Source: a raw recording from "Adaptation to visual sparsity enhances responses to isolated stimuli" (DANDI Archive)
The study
The authors image genetically targeted neurons of the motion-vision pathways in living, head-fixed Drosophila viewing light and dark patterns, and ask whether and how responses depend on stimulus sparsity, that is, whether contrast changes are rare and isolated or dense.

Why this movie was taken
It is one of many recordings across cell types of the ON (brightening) and OFF (darkening) pathways. It was not chosen for what it shows and may be uneventful. Mi1 neurons, ON-pathway medulla cells, express the calcium sensor GCaMP6f (metadata: +;UASGC6f;R19F01) in a 2-7-day-old female; brighter means more calcium. One two-photon plane of the optic lobe, which is built of repeating columns serving neighbouring points of the visual field. Top: background-subtracted fluorescence. Bottom: difference from each pixel's median in this clip (grey none, white brighter, black dimmer). First minute of a 13 min recording; 195 frames, 4 raw frames averaged in each, about 0.31 s apart at the stated 13 frames/s (the file also carries a conflicting rate of 3). Stimulus identity and times are not recorded; no scale. Both panels are smoothed; speckle is photon noise. Paired black and white edges may be tissue motion, whole-image jumps are not neural activity, and faint stripes may be stray stimulus light. Bleaching is not corrected.

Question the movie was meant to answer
Does Mi1 calcium change during visual stimulation, and if so where, when and in which direction?

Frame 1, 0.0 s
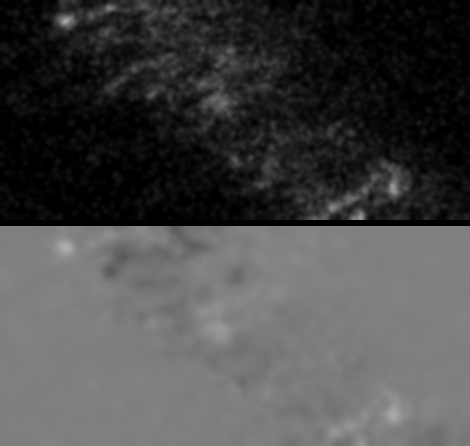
Mi1 neurons are columnar cells of the medulla, known from other work to occur about once per column, so that together they map the visual field. Each sends a neurite through the medulla, with dendrites in layers M1 and M5 and an axon ending in M9/10 [PMC5991427]. The lamina cell L1 hyperpolarises when light increases and releases less glutamate, which relieves Mi1 of inhibition through the glutamate-gated chloride channel GluClα. That synapse is not the whole switch: GABAergic inhibition through Rdl also shapes Mi1's ON response, and removing GluClα from individual cell types does not abolish it [PMC6845231]. Mi1 then depolarises, calcium enters, and it excites T4, the first direction-selective ON cells, probably through acetylcholine [PMC5435463]. GCaMP6f reports that calcium with a lag of a fraction of a second. The experiment asks how contrast steps, isolated or dense, drive this signal.

At the start, the Mi1 processes hold low, uneven calcium signal along an oblique band of neuropil. A compact spot at one end, a hazy patch mid-band, and a narrow strip ending in a rounded swelling at the other end all lie above their clip medians, while neighbouring stretches lie slightly below. The strip crosses the band as the processes of a single column would. These could be local calcium elevations in a few columns, but bleaching later in the clip or a small tissue shift could also produce them. Brightness alone reflects expression and how much process lies in the plane, so one frame cannot establish a light response, and I cannot assign layers confidently.

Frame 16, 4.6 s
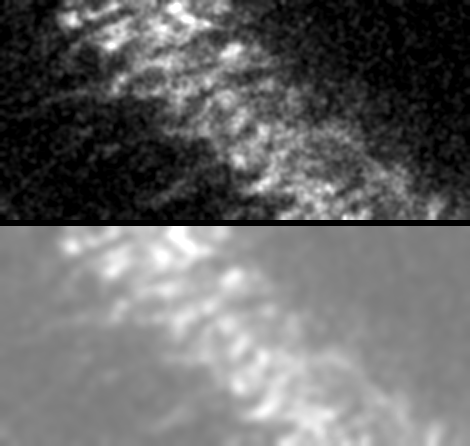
Mi1 calcium changes first in isolated columns, then across nearly the whole sampled array. Two of the spots raised at the start fade by about 1.5 s and the strip by about 2.5 s, faster than bleaching would explain, so they were probably decaying local calcium transients. At 2.8 s one Mi1 cell, or a few neighbours, abruptly lights up as a single unit: a thin neurite outside the band, a compact swelling at the band's edge and fainter arbors crossing the neuropil. Medulla cell bodies lie in the cortex outside the neuropil [PMC5991427], so this neurite is probably the cell-body fibre. The unit stays elevated through 4.0 s while most columns stay low, and no light change is detectable then, so it may be spontaneous or answer a very small stimulus.

Mid-band and far-end arbors begin to lift at 4.0 s, and by 4.6 s calcium has more than tripled along the band, including neurites beyond it. Photon noise outside the neuropil roughly doubles by 4.3 s, as when light from the display leaks into the detector. The background itself shifts by only about 2% of the band's rise, so leaked light did not create the Mi1 signal. A widespread brightening releasing many Mi1 cells from inhibition is therefore likely, which makes spontaneous or state-driven activity a weaker explanation for this rise.

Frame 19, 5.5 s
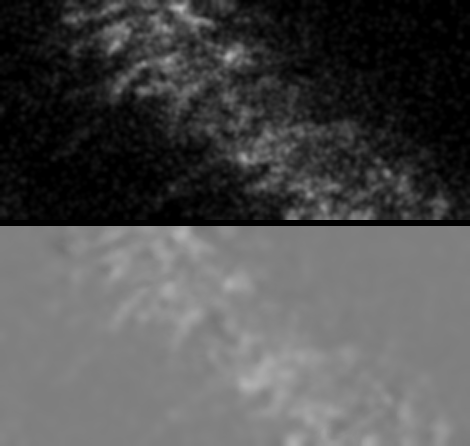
Mi1 calcium is now being cleared across almost the whole array, so the widespread rise was a transient of roughly a second rather than a lasting shift. The arbors hold near their peak until 4.9 s, are clearly lower by 5.2 s and sit only modestly above their clip medians by 5.5 s; the neurites beyond the band fade with them. Columns along the band fall nearly together, with no wave travelling along it, which suggests a shared drive ended. The middle stretch comes closest to its median, while a swelling at the band's edge and some arbors stay modestly raised.

The extra photon noise outside the neuropil drops back between 4.9 and 5.2 s, just as the fall begins, so the display probably darkened then. After a light decrement L1 depolarises, inhibition of Mi1 returns, calcium entry drops and pumps extrude the rest. Mi1 could also have begun adapting before the light went off, which frames this far apart cannot exclude. GCaMP6f unbinding probably slows the apparent decay. Bleaching is too slow to explain it, and the main arbors stay roughly in place.

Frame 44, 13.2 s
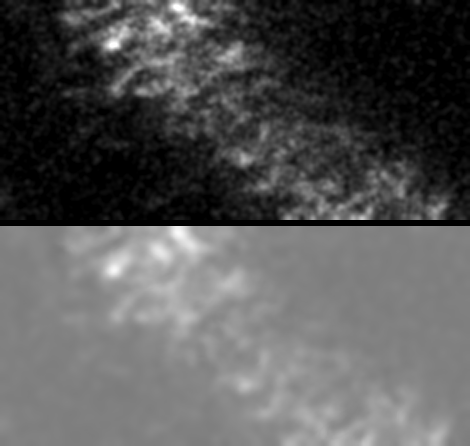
Mi1 calcium rises and falls on a regular two-second cycle across the array, so the earlier transient was the first of a series. After 4.6 s, peaks come at about 6.8, 8.6-8.9, 10.8 and 12.6 s, with lows near 8.0, 10.0 and 12.0 s. All parts of the band peak within about one frame of each other, and the same arbors and outlying neurites return each time, which argues against bleaching or progressive focus drift. After the first, later peaks are about 5-15% smaller, most clearly in the middle, a modest adaptation.

Photon noise outside the neuropil switches up and down with the same period, so the display was probably flashing over much or all of the field, about one second on and one off. Mi1 calcium starts up within a frame of each brightening, peaks about half a second later and begins to sag shortly before the light goes off. That is the ON-cell order: release from inhibition, a transient response, then inhibition restored. In other work Mi1 also responds transiently to full-field steps, settling to a plateau within 2 s [PMC6845231].

At 13.2 s the array is caught part-way down one decay. Both ends of the band still hold calcium while the middle has cleared further, so the unevenness reflects different decay rates or receptive-field timing more than different peak drive.

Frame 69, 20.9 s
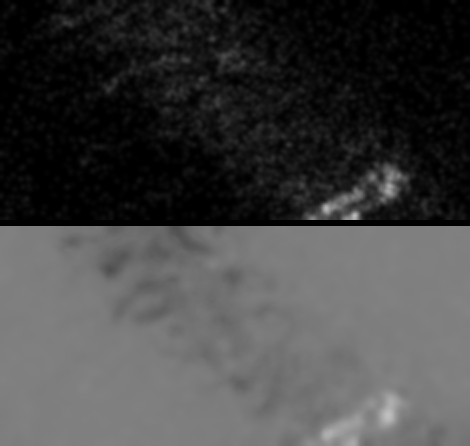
Mi1 activity switches from a shared rhythm to one local column. The array completes two more two-second cycles, peaking together at 14.8 and 16.6 s with a low at 16.0 s, then falls below its median by 18.5 s and stays there. The flash-linked photon noise also stops after about 17.2 s, so the full-field flashing probably ended. The middle stretch is strongly raised at each peak, so its weakness at 13.2 s reflected faster decay more than expression.

Out of this quiet state, one Mi1 cell or a few neighbours begin to load calcium at about 19.7 s and are far above median by 20.9 s. Their signal forms a narrow strip crossing the band, ending in a compact arbor, as expected of processes running through one column's depth. It is the same strip that was raised when the clip began. Nearby columns stay low, which excludes a global gain change, and no change in stray light is detectable as it starts. A small, isolated brightening in that column's receptive field would fit, but so would spontaneous activity in a column prone to it. The others' low signal may simply be rest, since the median includes active periods; it does not demonstrate surround inhibition.

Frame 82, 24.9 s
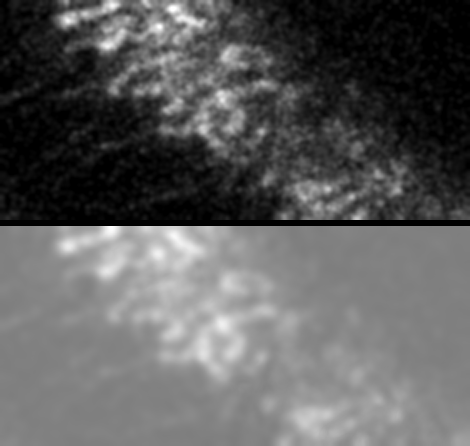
The lone Mi1 column keeps its calcium high for about three seconds while the rest of the array rests, and the array is then recruited around it. Its strip peaks near 21.2 s and stays within roughly a fifth of that peak through 23.7 s. GCaMP6f should have decayed noticeably in that time, so calcium was probably still entering, driven by a persistent or repeated local brightening or by spontaneous depolarisation.

Other arbors load weakly by 23.7 s, and calcium then climbs steeply in order along the band. The far end reaches half its height at about 24.1 s and the middle at 24.4 s, while the stretch between the middle and the lone column is only modestly raised at 24.9 s. The lone strip has meanwhile lost about a quarter of its signal, and neighbouring arbors match it. It remains clearly active, so this is a partial decline and not a shut-off. The staggered recruitment argues against state-wide arousal or a gain change and favours spatially patterned light, perhaps brightness spreading across the visual field. Photon noise outside the neuropil creeps up from about 21 s instead of jumping as it did during the flashes, which would suit that. Local darkening, adaptation, surround inhibition or slight tissue movement could explain the strip's dip.

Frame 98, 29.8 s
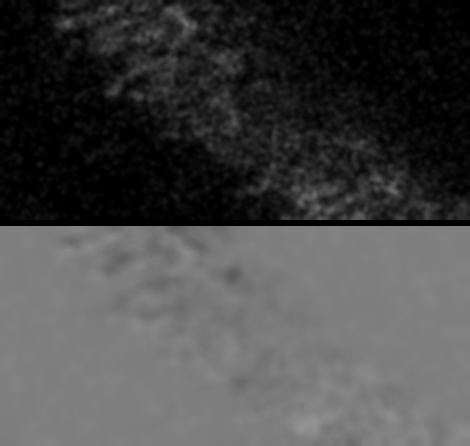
Mi1 columns stay loaded with calcium for about four seconds, then a final peak travels along the array and clearance follows it in the same order. The stretch that lagged at 24.9 s joins by 25.8 s and sags to a low at about 27.4 s, while the far end has only a brief, small dip and is high again at 27.4 s. From there the peak moves in sequence: the far end at about 27.4 s, the middle at 27.7-28.0 s, the lagging stretch at 28.3 s and the lone-column end at 28.6 s. Crossing the sampled columns takes about 1.2 s, whereas the earlier flash responses peaked everywhere within about a frame.

An ordered peak over a retinotopic array is what a bright edge or bar moving through neighbouring receptive fields would produce, each column releasing from inhibition as it passes. A shared arousal signal or focus drift would not readily do this. The far end and middle lose half their calcium by about 28.8 s and the lone-column end about half a second later. By 29.8 s the far end lies slightly below its median while the end that held the lone column remains a little raised, because it was driven last. That end was active alongside its neighbours, which weakens sustained surround inhibition as the explanation for the lone strip's earlier dip.

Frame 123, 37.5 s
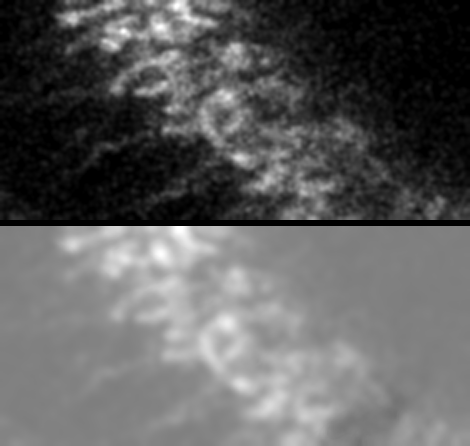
Mi1 cells rest for several seconds with low calcium, then most of the array is recruited again within about a second. The slightly active end that held the lone column falls below its median by 31.1 s, so its signal at 29.8 s was a fading tail. The array stays low through 33.8 s, as expected under steady or dim light with glutamatergic inhibition in place. That is probably near baseline, since the median includes active periods.

Small local rises appear in far-end and middle arbors at 35.1 and 36.3 s, perhaps answering weak or isolated brightening. Between 36.3 and 37.5 s calcium climbs steeply there and in the neurites beyond the band, while part of the lone-column end stays at or below its median. This uneven recruitment suggests spatially patterned light, although stimulus times are missing. The same arbors return strongly, so bleaching or lost focus did not cause the quiet. Their ring shapes probably outline processes around unlabelled column cores.

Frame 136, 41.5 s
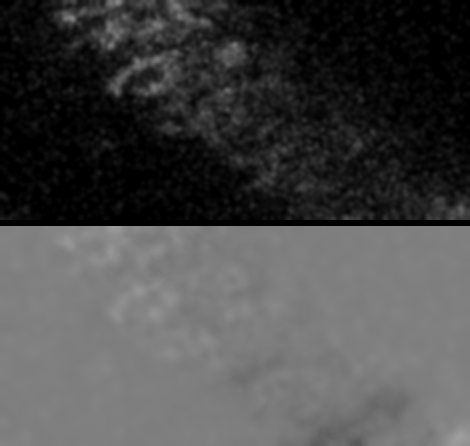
Mi1 calcium completes its spread across the array, then is cleared in an orderly wave that starts at the lone-column end. That end, still low at 37.5 s, is strongly loaded by 38.2 s but has lost half its calcium by about 39.1 s. Half-clearance then passes the adjoining stretch near 39.5 s, the middle near 39.9 s and far-end arbors after 40.2 s, with the extreme far end last. The order is strict from one end to the other, and its direction is opposite to the peak that travelled along the band near 28 s.

The rise was more nearly simultaneous, with the lone-column end only slightly late, so those columns were active for the shortest time. A shared arousal signal would not readily produce an ordered clearance. A dark edge, or the trailing edge of a bright pattern, moving through successive receptive fields would, restoring inhibition column by column while pumps remove the calcium. Intrinsic differences in decay remain possible.

A second, weak rise then reaches much of the array at about 40.9 s. The middle and lone-column arbors gain roughly a tenth of their range, the far end holds its level for about 0.6 s, and a spot at the extreme lone-column end gains most. So widespread a gain is more likely a small shared brightening than edge motion. Far-end arbors, including a ring, keep a shrinking tail through 41.5 s.

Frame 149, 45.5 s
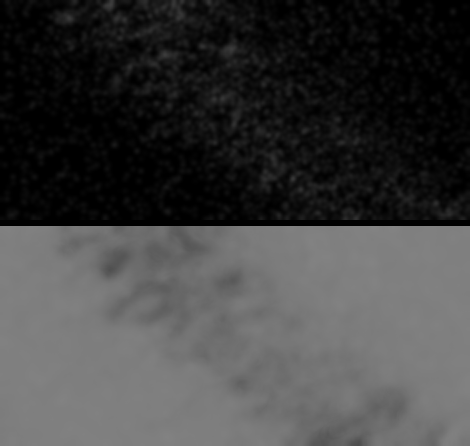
Mi1 cells finish clearing their calcium and the whole sampled array comes to rest. The far-end tail drops from above to about or slightly below its median between 41.5 and 42.2 s, with the ring of processes still faintly visible. It declines a little further to about 43.7 s and then stays flat. A fast fall that slows toward a floor is what pumps and GCaMP6f unbinding would produce once calcium entry stops, and it is too quick for bleaching.

The compact spot at the lone-column end, the strongest part of the weak rebound at 40.9 s, fades smoothly by 42.2 s along with the other arbors, so it was probably a brief calcium response too.

From 43.7 to 45.5 s no column rises convincingly above the noise. The deepest deficits lie in arbors that were strongly active earlier, so they probably mark lost activity rather than extra inhibition in those cells. Steady or dim light, with inhibition of Mi1 restored, would fit, much like the rest before 35 s.

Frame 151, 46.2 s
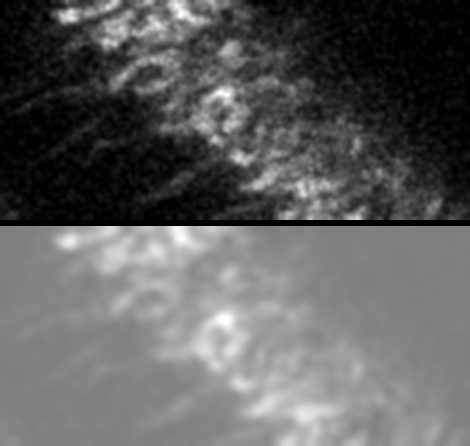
Mi1 cells leave rest abruptly, and calcium loads most of the sampled array within about 0.6 s, unevenly from column to column. By 45.8 s a mid-band ring of processes and its nearby arbors lead, along with the extreme far end and a few patches toward the lone-column end. The far-end ring between the two leading sites is still near its median, and part of the lone-column end is still below it. By 46.2 s these have risen too, though the lone-column end remains weaker.

Because separated sites lead while columns between them lag, a single sweep along the band does not explain the onset. Spatially patterned brightening, lifting glutamatergic inhibition at slightly different times or strengths, fits better; differing baselines or expression could exaggerate the lag. The lone-column end also rose late at 37.5 s, so a similar stimulus may have repeated.

Several outlying neurites light up as well, but partly different ones at each moment, so slight focus drift may contribute. The strong recovery confirms that the preceding rest was not bleaching.

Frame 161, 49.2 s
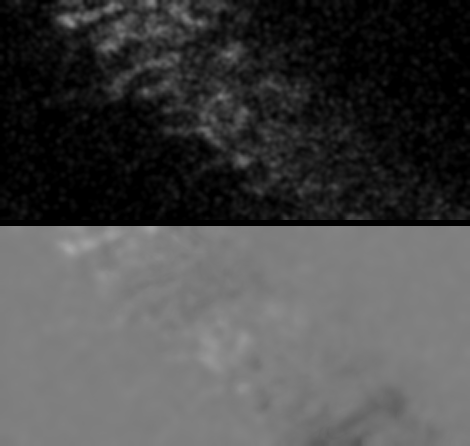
Mi1 cells complete a burst of calcium entry and then clear it in an ordered wave that begins at the lone-column end. The mid-band ring dominated at 46.2 s, but neighbouring arbors and the lone-column end catch up by 46.8 s. The peak then moves toward the far end, from about 46.8 s at the lone-column end through 47.1 s to about 47.4 s in middle and far-end arbors. Half-clearance follows in the same order, from about 47.6 s to 48.5 s. Calcium declines more slowly to 49.2 s, leaving faint tails at the far end and mid-band ring.

The same direction of clearance occurred from about 39 to 41 s, and the two episodes resemble each other in space and time, so a repeated moving pattern is likely. Columns at that end could instead have a higher threshold or faster decay, but such differences would have to be graded smoothly along the band. Photon noise outside the neuropil is still raised at 47.7-48.6 s while calcium falls, so the display was probably not yet dark: passage of a moving stimulus, or adaptation, explains the drop better than light going off everywhere. Part of the lone-column end falls below its median, probably reflecting a median raised by earlier activity and not extra inhibition.

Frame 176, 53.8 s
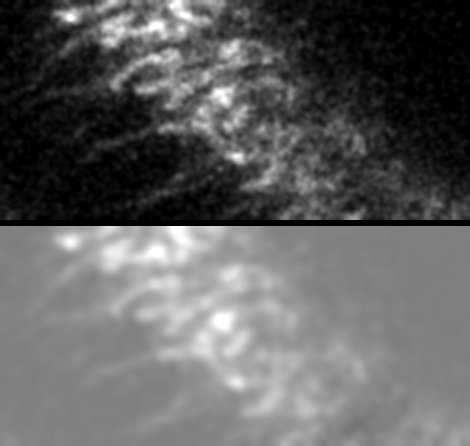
Mi1 cells clear the last of their calcium, rest for about two seconds, and then reload almost the whole array. The far-end and mid-band tails fade by about 50.8 s, and the signal stays flat near its floor through 52.3 s, as expected while glutamatergic inhibition is in place.

Calcium entry resumes by 52.9 s, most clearly in the mid-band ring and its neighbours. The far-end arbors have barely lifted and remain below their medians, partly because earlier activity raised those medians. By 53.8 s the far end matches or exceeds the middle, and several outlying neurites light up with it.

At the 46 s onset the extreme far end was among the leaders; this time it lags, so a fixed recruitment order is unlikely and spatially varying light fits better. The lone-column end again trails, with part still near or below its median. This repeat fits a weaker or later brightening there, but also less responsive columns.

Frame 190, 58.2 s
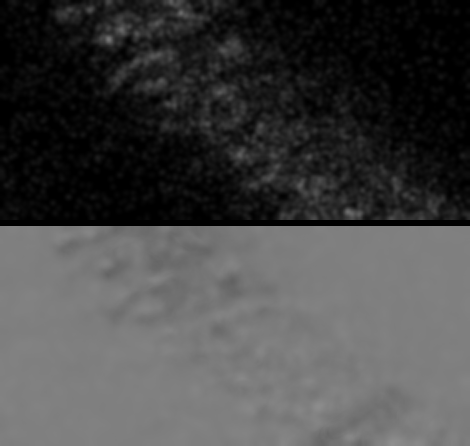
Mi1 cells complete recruitment, hold calcium high for about two seconds, and then a dip and a second peak travel along the array from the far end. The lone-column end, still trailing at 53.8 s, is loaded by 54.5 s and stays strong at 55.4 s. The middle dips first, at about 55.7-56.0 s, and the lone-column end by 56.0-56.3 s, while far-end arbors stay high. The second peak reaches the far end at about 56.0 s, the middle at 56.3 s and the lone-column end at 56.6-56.9 s. Such a partial fall and reload implies renewed calcium entry, and its orderly progress suits a bright edge or bar crossing successive receptive fields.

Calcium then falls steeply everywhere, the far end about half a second ahead of the lone-column end, and reaches or dips just below its median by 58.2 s, consistent with inhibition returning and pumps extruding calcium. This time the lone-column end clears last, so the faster intrinsic decay I suggested at 49 s is unlikely: the order follows the direction of the wave.

The same sequence, from late joining through sag and travelling peak to clearance, ran from 24.9 to 29.8 s, about 28.6 s earlier. A repeated moving stimulus would explain that, though its timing remains unrecorded.

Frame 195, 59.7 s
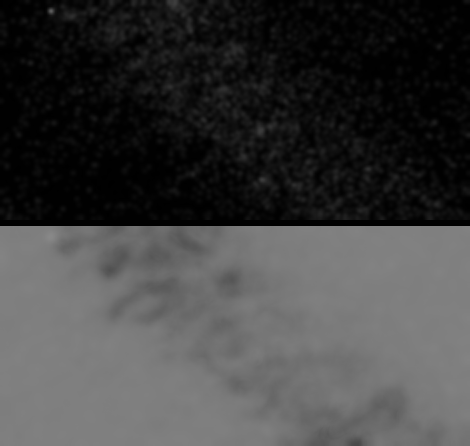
Mi1 cells finish clearing their calcium, and the array ends the clip at rest. The near-median level at 58.2 s was therefore still a decaying tail. Both ends of the band are already slightly below their medians then and sink further by 58.8 s. The middle follows by 59.1 s, its ring of processes fading into the haze, and little changes after that. This slowing toward a floor fits pumps and GCaMP6f unbinding after entry stops, probably with inhibition restored. The deepest deficits outline previously active arbors, so they mark lost activity and not necessarily calcium below rest. Slight focus loss could contribute, but earlier rests reversed.

Over this minute, Mi1 calcium rose from a low floor and returned to it in three ways: in one column alone, in seven synchronous two-second cycles, and in longer episodes whose peaks or clearances travelled along the array in either direction. The cycles ran in step with stray light reaching the detector, which is good indirect evidence that Mi1 responds to brightening. For the travelling episodes the moving stimulus remains inferred.

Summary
Mi1 neurons carry the ON signal from lamina to T4, roughly one cell per column. From other work, brightening hyperpolarises L1, which lifts its glutamatergic inhibition of Mi1, and GABAergic inhibition also contributes [PMC6845231]. Mi1 then depolarises, and GCaMP6f reports the calcium that enters.

Here, Mi1 calcium rose from a low floor in three ways. One Mi1 cell or a few neighbours lit up alone at 2.8-4.0 s, and another column loaded alone from 19.7 s and held its calcium for about three seconds. Seven array-wide transients recurred every 2.0 s, peaking from 4.6 to 16.6 s, with all parts of the band peaking within about a frame. Four longer episodes followed, at about 24-29, 36.6-40, 45.8-48.5 and 53-57.5 s, with rests between and a quiet end. In these a peak or a clearance passed along the array in about one to two seconds. It ran from the far end to the lone-column end near 28 and 56 s, and the other way near 39 and 47 s, as expected if a pattern moves across neighbouring receptive fields. Falls slowed toward a floor, consistent with pumps and sensor unbinding after entry stops.

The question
Yes: Mi1 calcium changes, it mainly increases, and the first series of rises is very probably driven by light. No stimulus log exists, but photon noise outside the neuropil switches up and down with the two-second cycle, as light from a flashing display would make it. That background shifts by only about 2% of the Mi1 rise, and in later episodes Mi1 is as bright with much less of this noise, so neither is a copy of the other. Calcium starts up within a frame of each brightening, peaks about half a second later, sags slightly before the light goes off and then clears: ON polarity. In single recordings of other flies showing the same background flicker, L5 rises with the light while L1 and Tm1 are high when it is off. The later episodes are ordered in space, which fits moving bright or dark edges, but their stimulus is inferred. Arbors change most and outlying neurites follow, less strongly. Values below the median at rest do not show suppression. The movie cannot give exact latency or compare sparse with dense stimulation. The lone columns lit up without detectable stray light, so they may be spontaneous.

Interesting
1. The lone column is the same strip that was raised when the clip began. It lost about a quarter of its signal as neighbours loaded at 24.6-24.9 s. Local darkening, adaptation, surround inhibition or slight movement could explain this, and it was soon co-active with them. Recording it in darkness, and brightening its receptive field with and without a surround, would separate spontaneous activity from a surround effect.

2. The episode at 24-30 s recurs about 28.6 s later with a similar space-time pattern, and the one at 36-43 s recurs about 8.6 s later, more closely still. Two mirror-image directions, each seen twice, make repeated moving stimuli likely. Correlating column traces across all 13 minutes with the stimulus log would test it.

3. Outlying neurites rise and fall with the arbors. Medulla cell bodies lie outside the neuropil [PMC5991427], and at 2.8-4.0 s one such neurite ran straight into a single active arbor, so they are probably cell-body fibres carrying depolarisation or calcium beyond the synaptic neuropil. Confidence is moderate, because focus drift may contribute. Sparse labelling with volumetric calcium and voltage imaging would test it.

